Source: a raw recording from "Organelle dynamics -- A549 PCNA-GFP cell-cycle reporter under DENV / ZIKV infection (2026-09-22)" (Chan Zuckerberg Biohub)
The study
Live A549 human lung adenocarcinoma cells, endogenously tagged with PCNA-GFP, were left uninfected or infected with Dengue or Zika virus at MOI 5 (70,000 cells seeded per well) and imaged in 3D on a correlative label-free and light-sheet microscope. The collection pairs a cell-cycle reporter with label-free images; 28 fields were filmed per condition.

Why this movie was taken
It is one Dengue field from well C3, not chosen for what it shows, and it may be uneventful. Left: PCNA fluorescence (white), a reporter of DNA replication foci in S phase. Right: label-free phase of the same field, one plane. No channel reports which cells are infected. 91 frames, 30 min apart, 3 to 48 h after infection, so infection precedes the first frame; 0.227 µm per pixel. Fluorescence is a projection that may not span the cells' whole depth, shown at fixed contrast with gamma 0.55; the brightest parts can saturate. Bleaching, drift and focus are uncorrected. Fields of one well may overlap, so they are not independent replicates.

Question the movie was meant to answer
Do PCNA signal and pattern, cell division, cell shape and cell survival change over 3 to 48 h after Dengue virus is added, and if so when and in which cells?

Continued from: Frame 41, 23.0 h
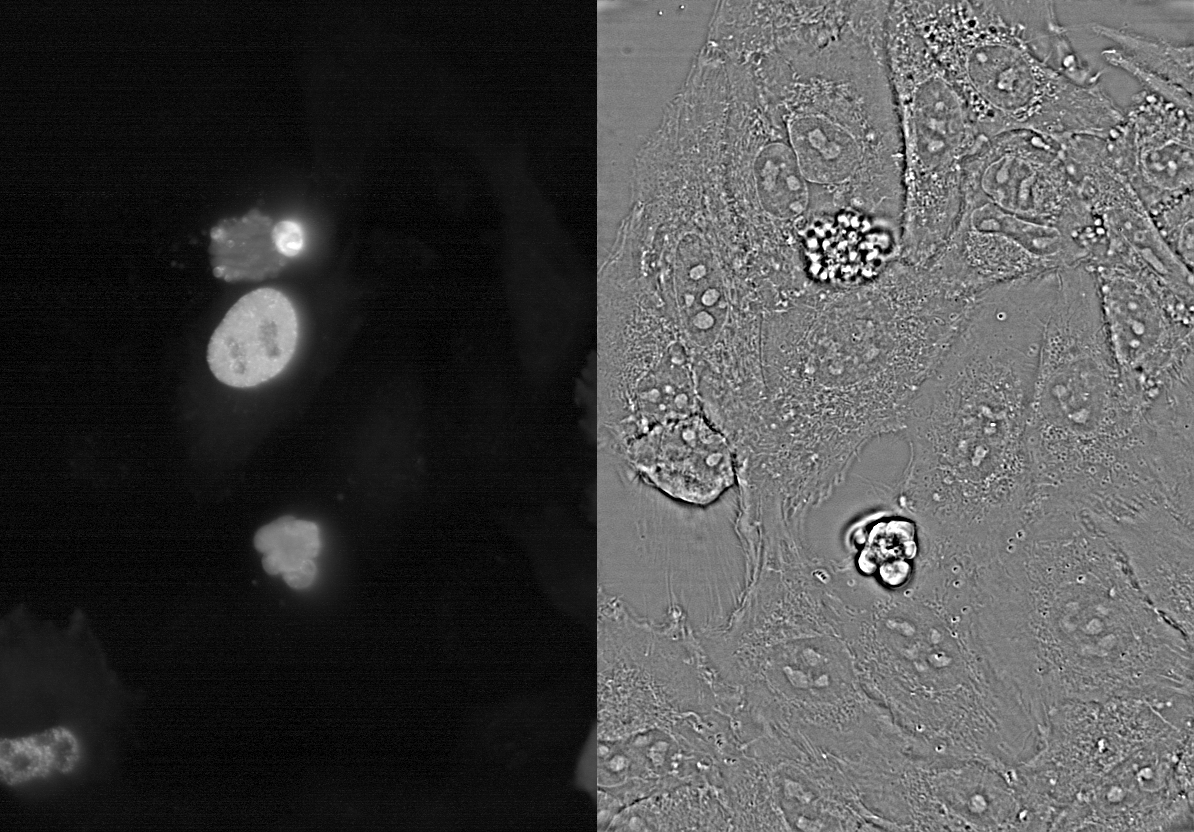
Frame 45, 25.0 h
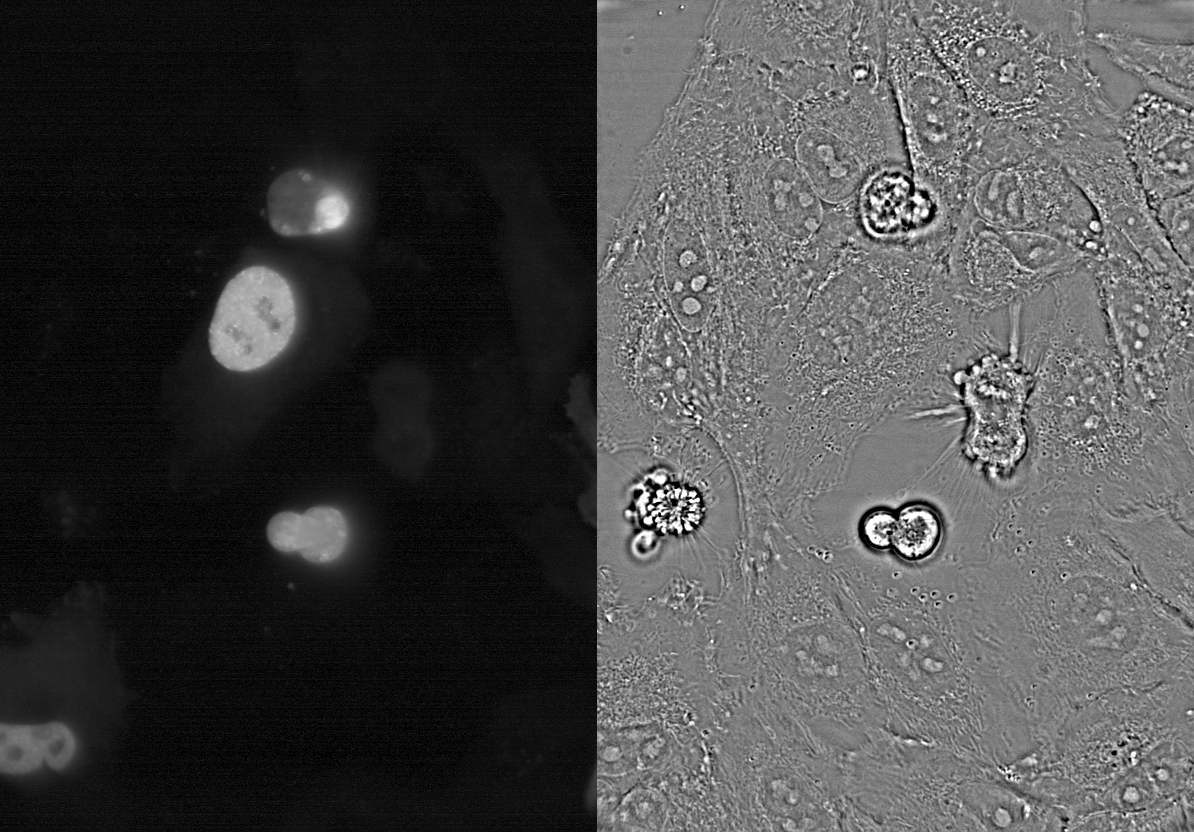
Death has now spread to an unlabelled cell, while a neighbour still divides. The contracting edge cell, its fate open at 23.0 h, is blebbing all over by 23.5 h, then shrinks to a granular body on retraction fibres with no daughters, as in apoptosis. Death is therefore not confined to brightly labelled cells, which weakens reporter-linked light damage as the sole cause; Dengue remains plausible but unproven.

Beside the dead lone cell, a very faintly fluorescent cell loses its nucleoli and condenses its chromosomes by 24.5 h, then is pinched in two at 25.0 h with separated chromatin bars: anaphase and cytokinesis follow within half an hour.

Both earlier dead bodies still hold PCNA, so their membranes have probably not fully ruptured. The upper body's bright ball vanishes and returns, probably by moving out of the imaged depth. The lower-edge nucleus keeps its foci to 23.5 h and loses them by 24.5 h while its nucleoli stay crisply outlined, so focus is not the reason. Clamps came off after about 3 h, far short of the pair's S phase; replication may have been aborted, or the foci were a transient stress response. The surviving sister remains in apparent G2, 5 h after its foci cleared; two uninfected cells from this experiment divided after 2–3 h.

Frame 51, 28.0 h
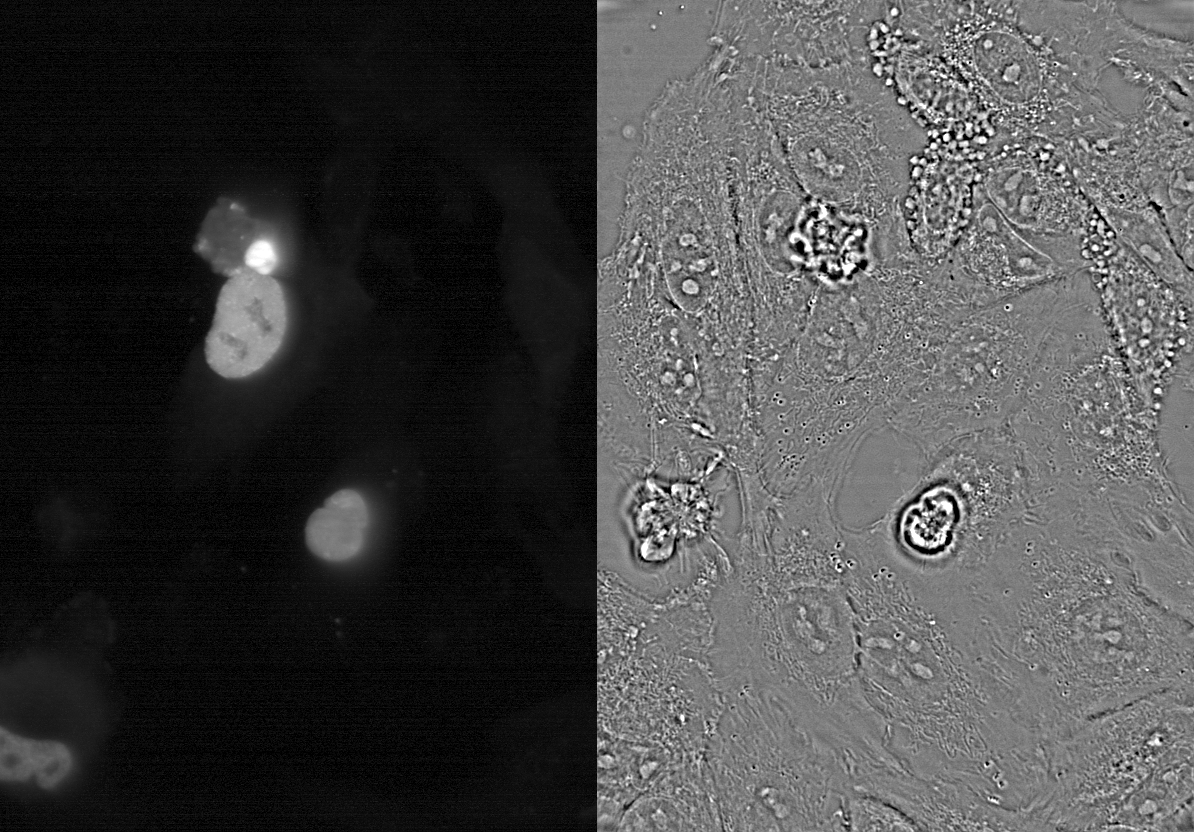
The field is still dividing around its corpses, with no new death. The daughters of the cell dividing beside the dead lone cell flatten and rebuild nuclei by about 26.0 h. Above, an elongated, very faintly fluorescent neighbour of the upper corpse becomes two joined round bodies at 26.5 h and two spreading cells with nuclei by 27.5 h, so cytokinesis is intact there. Bright vesicles line both daughters and, increasingly, the cell beneath them along the side edge. They could be lipid droplets, vacuoles or small blebs, and do not identify infection.

The upper corpse breaks into small PCNA-bearing fragments around a compact bright ball, and shifts toward its sister after the neighbour rounds against it. The lone corpse draws its blebs into one body. Both keep PCNA, so secondary rupture remains incomplete.

The surviving sister keeps smooth PCNA about 8 h after S phase, without mitosis. This exceeds the 2–3 h of two uninfected cells and suggests prolonged G2, perhaps checkpoint arrest, but neither virus nor light can be assigned as the cause. The lower-edge nucleus is lobed and stays free of clear foci, so replication has not visibly resumed there.

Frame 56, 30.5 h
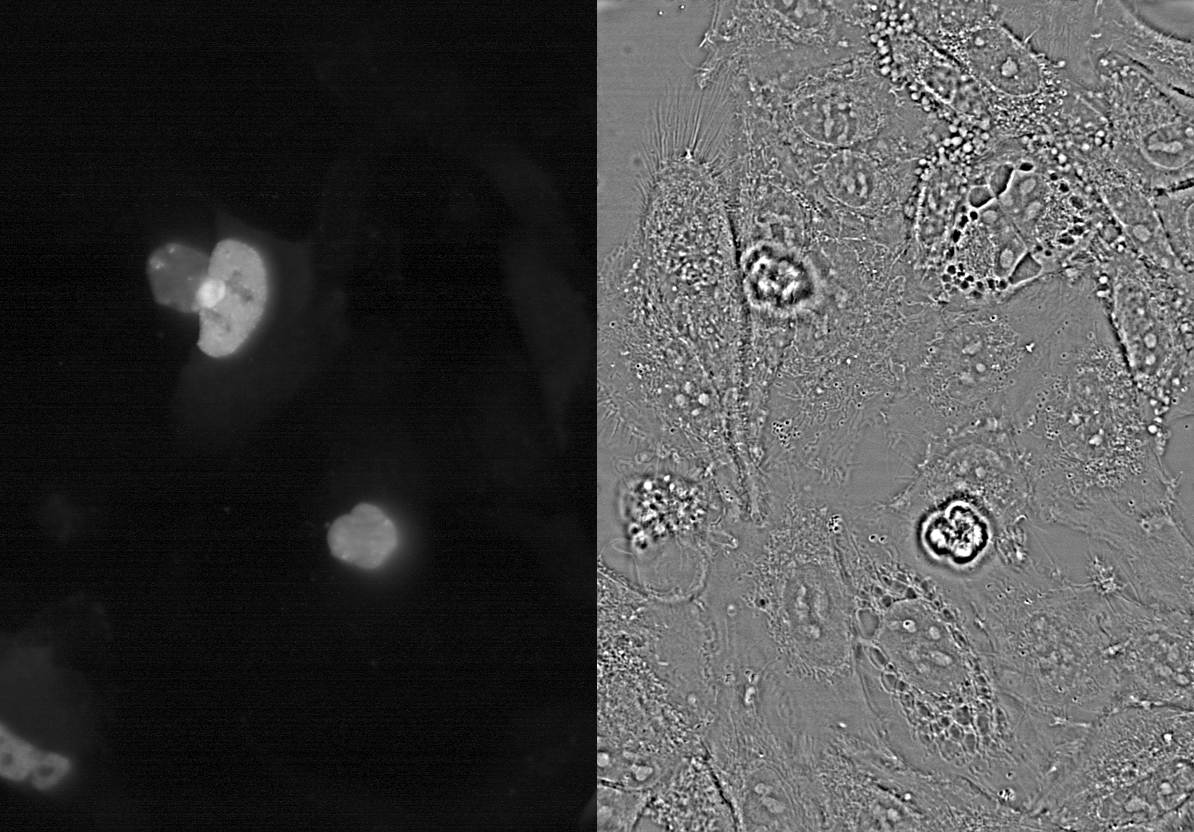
Cytoplasmic vacuolation now appears. Below the lone corpse, a flat unlabelled cell gains faint vesicles at 29.0 h, and by 30.5 h a honeycomb of clear vacuoles surrounds its intact nucleus. One or two cells beside the vesicle-laden neighbours follow abruptly at 30.0 h. Swollen ER or endosomes could produce this. In other work Zika drives ER-derived vacuolation that ends in death (PMC6971992), but Dengue cannot be assigned here, and stress is an alternative.

Mitosis continues alongside. The cell above the upper corpse is flat but has lost its nucleoli at 28.5 h, as in prophase, shows a metaphase plate at 29.0 h, and leaves two daughters that rebuild nuclei by 30.0 h. At the top edge another cell is round on retraction fibres at 28.5 h and has respread by 29.0 h, so it probably divided, with most of it out of view. A cell toward the lower side contracts at 29.0 h and is two flat cells by 29.5 h.

The unlabelled corpse balloons a thin-walled bleb, probably secondary necrosis. The upper corpse's PCNA ball passes over the surviving sister's nucleus, then dims beside its indented edge; compression or engulfment is possible. That nucleus remains smooth, without mitosis.

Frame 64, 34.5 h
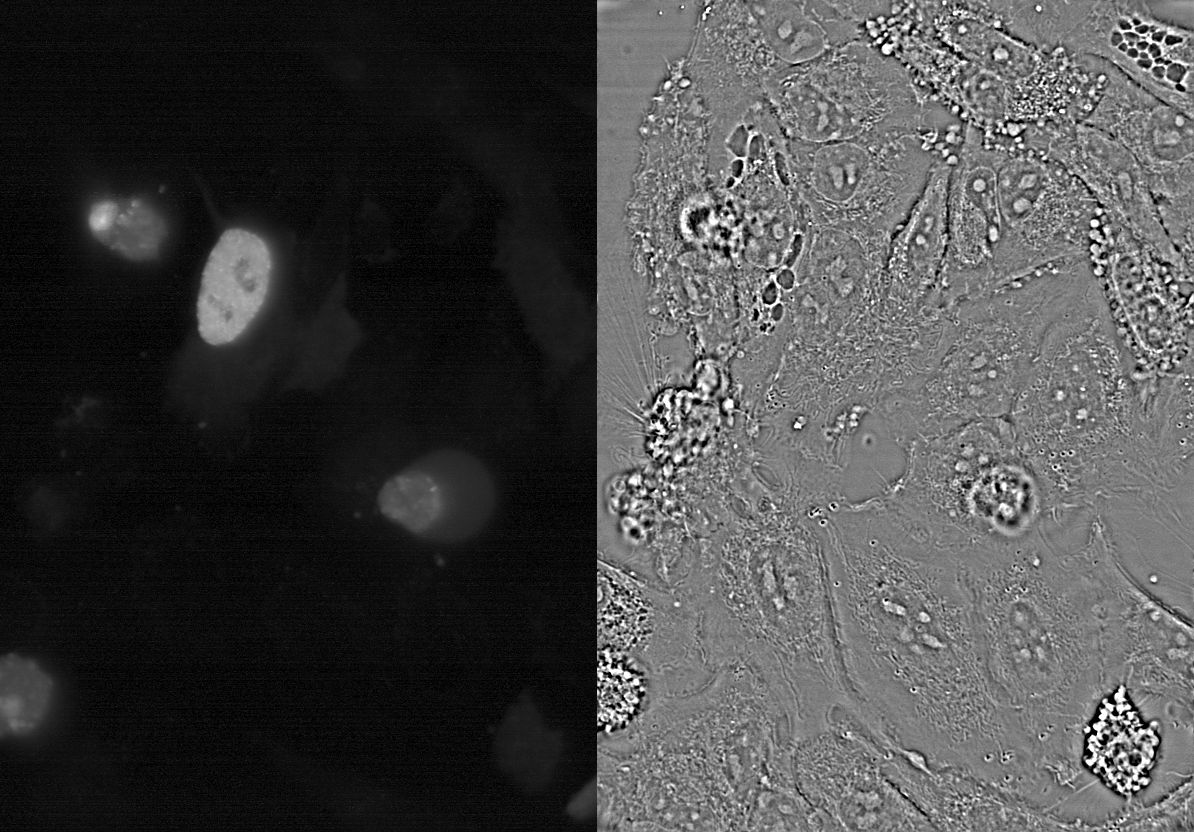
Death now claims more cells, while vacuolated cells recover. Between 32.5 and 33.0 h the labelled lower-edge cell loses its lobed nucleus and blebs, then PCNA fills a round, granular body. An almost unlabelled cell toward the opposite lower corner blebs at 33.0 h and shrinks. By 34.5 h another body collapses on retraction fibres beside the old unlabelled corpse, possibly a daughter of the elongated cell that showed a metaphase plate at 31.0 h and was two cells by 31.5 h. These look apoptotic; Dengue remains plausible but untested.

Both vacuolated areas clear, by about 33.0 and 34.0 h, leaving intact nuclei, so vacuolation here is reversible, which suggests transient fluid or osmotic imbalance rather than committed death. New vacuoles appear by the upper corpse and at the top edge. A lower-edge cell still divides at 33.0 h.

The lone corpse balloons abruptly between 33.0 and 33.5 h, and its PCNA signal falls by about half in that step: probable secondary necrosis, with the membrane failing some 12 h after collapse. The surviving sister's nucleus regains its oval as the upper corpse moves off, favouring compression over engulfment. It remains undivided about 14 h after S phase, strengthening the case for G2 arrest.

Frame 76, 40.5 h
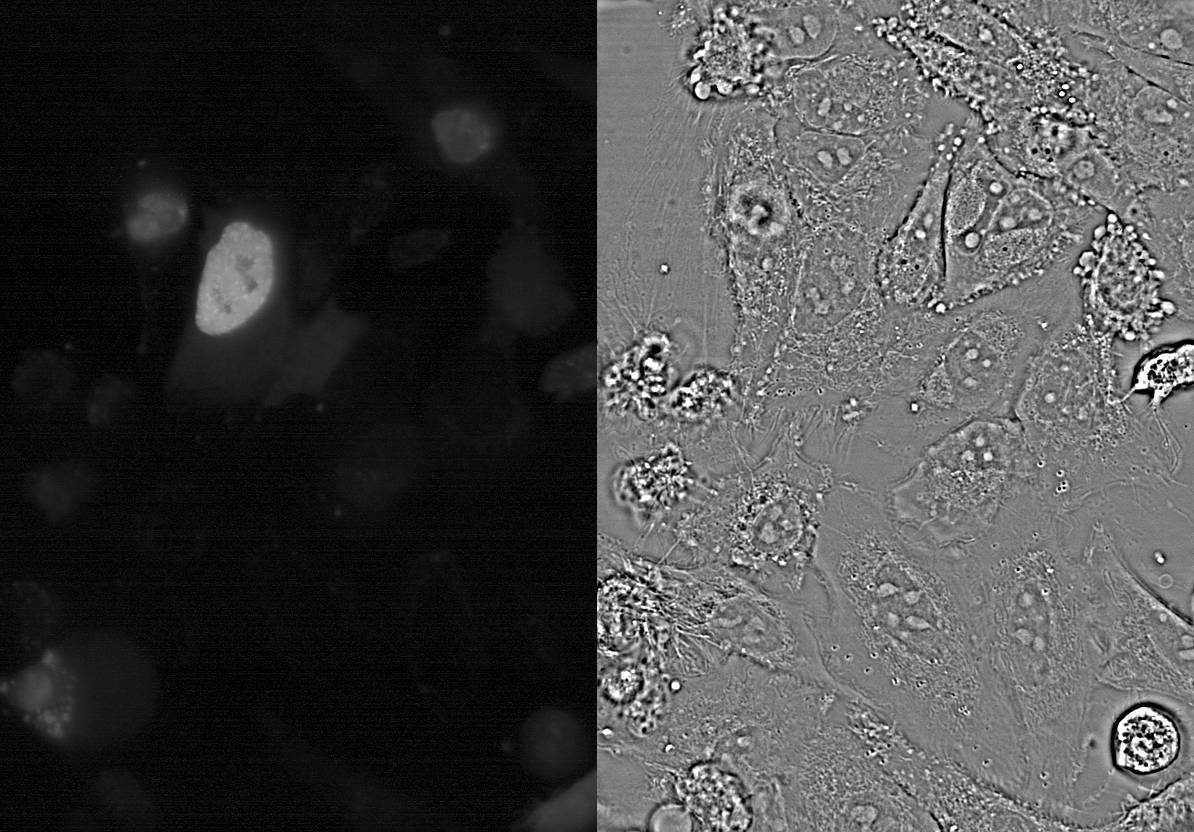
Death accelerates, though one more division succeeds. An unlabelled cell below the old corpses is caught pinching in two at 35.5 h; its daughters are joined only by a bridge at 36.0 h and are later flat with nuclei, so the mitotic machinery still works. Against that, new granular, blebbing bodies appear beside the older corpse at 37.0 h, at the lower edge by 38.0 h, at the side edge by 39.5 h and at the top edge at 40.5 h, mostly apoptotic in form. Dengue remains plausible; crowding, medium exhaustion and light remain alternatives.

Older corpses keep changing. The body that blebbed near the lower corner at 33.0 h draws in its blebs and becomes a smooth, round sphere by 38.5 h. The dead lower-edge cell balloons a PCNA-dim bleb by 38.0 h, probably secondary necrosis about 5 h after collapse. The lone corpse leaves its site by 36.5 h, when a similar dim PCNA body appears among the vesicle-laden cells; it may have detached and resettled there. The top-edge vacuoles clear by 35.5 h, again reversibly.

The surviving sister keeps smooth PCNA, still undivided about 20 h after S phase, strengthening the case for G2 arrest. Its PCNA signal is about a third lower than at 22 h; reduced PCNA or bleaching could explain it.

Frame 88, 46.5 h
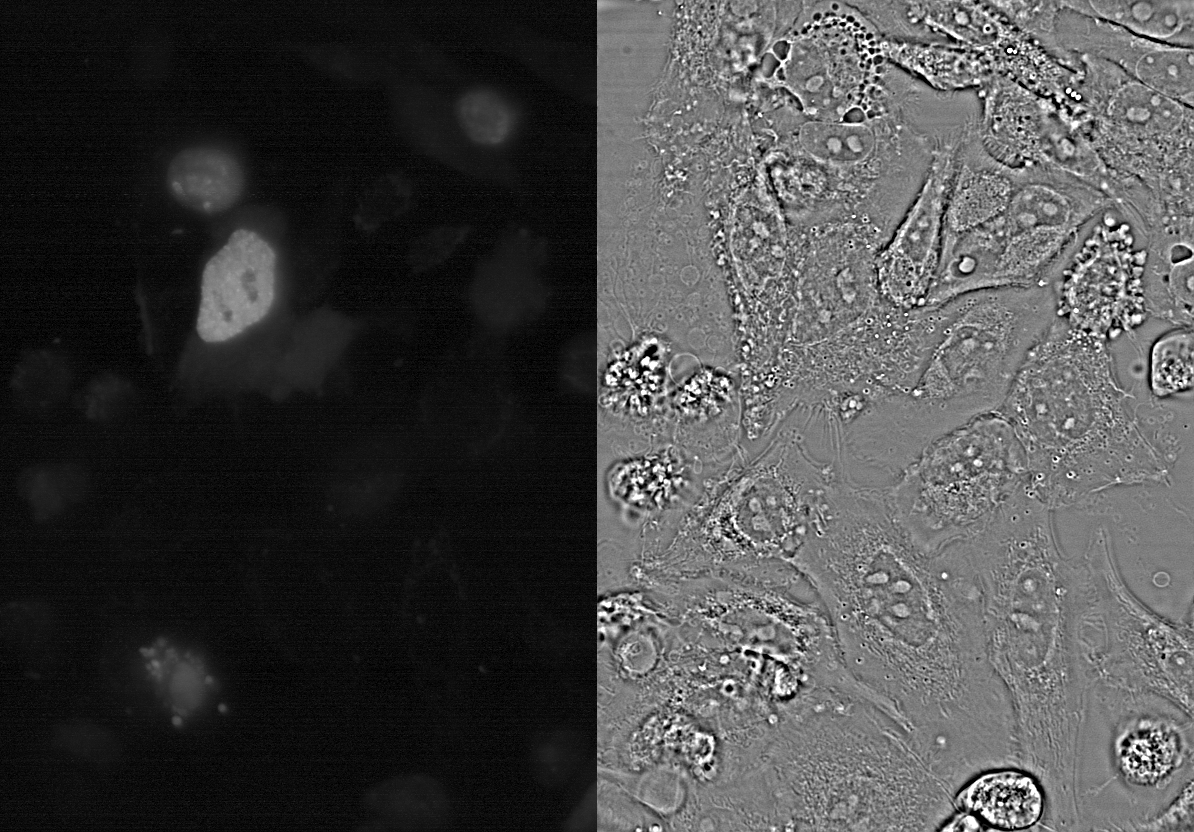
The culture is now mainly accumulating and shuffling corpses; no completed division is evident. The body near the lower corner, dead since it blebbed at 33.0 h, buds a clear bleb at 41.0 h, balloons at 41.5 h and is a shrunken granular remnant from 42.5 h. This is probably secondary necrosis, about 8 h after its collapse. A flat cell at the lower edge contracts and blebs from 43.5 h, blebs broadly again at 45.0 h and is a compact granular body beside a smaller one by 46.5 h; death is likelier, though a failed late division is possible.

The upper corpse moves off the cell sheet by 42.5 h, rounds up and returns above the surviving sister. The lower-edge corpse shifts inward over a spreading neighbour and loses its dim balloon while keeping PCNA-bearing fragments. Live cells are probably dragging both, though engulfment of the second cannot be excluded.

A ring of vacuoles surrounds an intact nucleus at the top edge from 44.5 h, persisting for 2 h. The sister remains undivided about 26 h after S phase, with nearly smooth PCNA and no new foci, fitting durable G2 arrest, though PCNA alone cannot exclude that it slipped into a tetraploid G1-like state. Many unlabelled cells stay flat and intact, so death is selective, for reasons unknown here.

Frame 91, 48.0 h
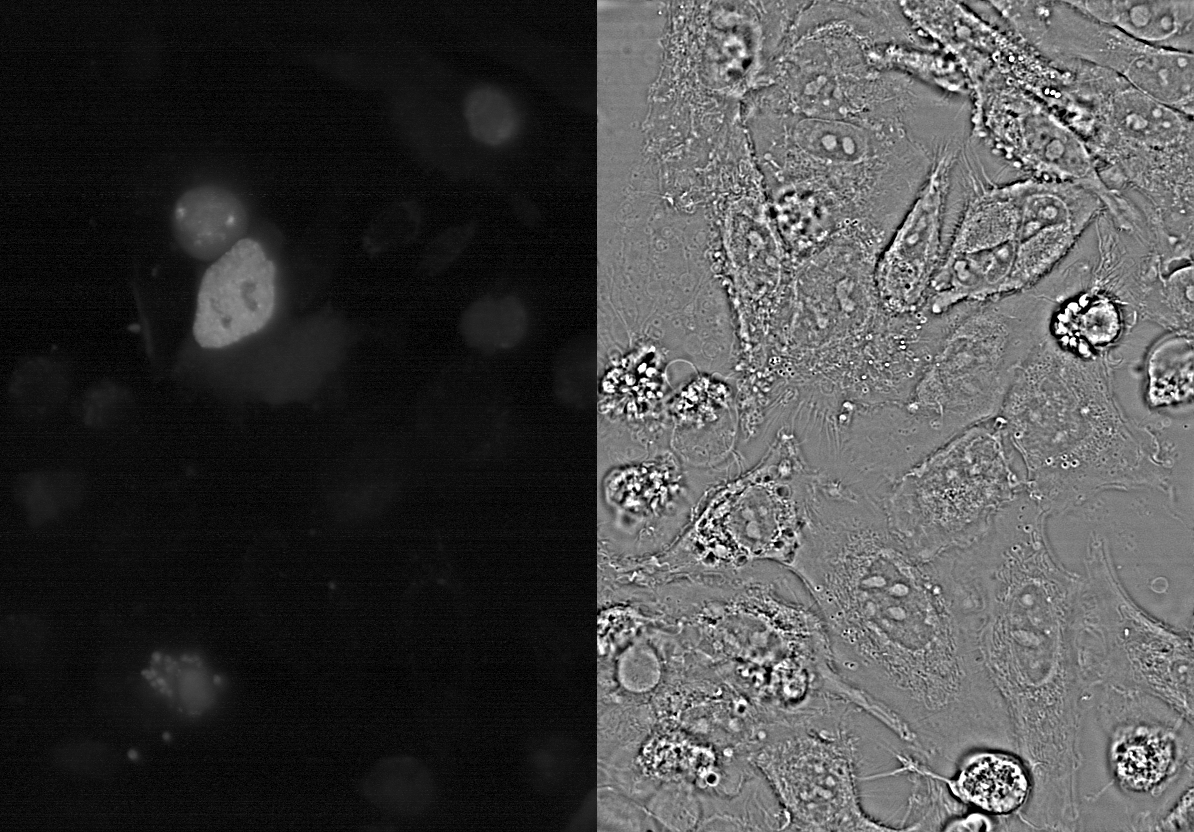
Death and division still coexist at the end of the movie. The blebbing cell near the side edge stays broad until 47.0 h, then by 47.5 h contracts into a dense body on retraction fibres, its faint PCNA gathered into a compact disc; it produces no daughters, so this is probably apoptosis. A flat lower-edge cell instead rounds at 47.0 h and is respreading by 47.5 h, with a nucleus visible by 48.0 h, so mitosis is likely, although a sister is not in view. The compact pair beside it stays granular and unspread, favouring death.

The top-edge cell loses its vacuoles by 47.5 h and keeps its nucleus, another reversible episode, while a cell near the older corpses contracts, with dark perinuclear vesicles prominent by 48.0 h.

The surviving sister's nucleus briefly bulges at one end but keeps nearly smooth PCNA, undivided about 28 h after S phase, when two uninfected cells from this experiment needed only 2–3 h. Its PCNA has fallen by over 40% since 22 h; a non-cycling uninfected nucleus did not dim over the same time, so bleaching alone is an unlikely explanation, and PCNA synthesis may have dropped. Arrest and the rising deaths fit Dengue stress, but without knowing which cells are infected, the cause remains open.

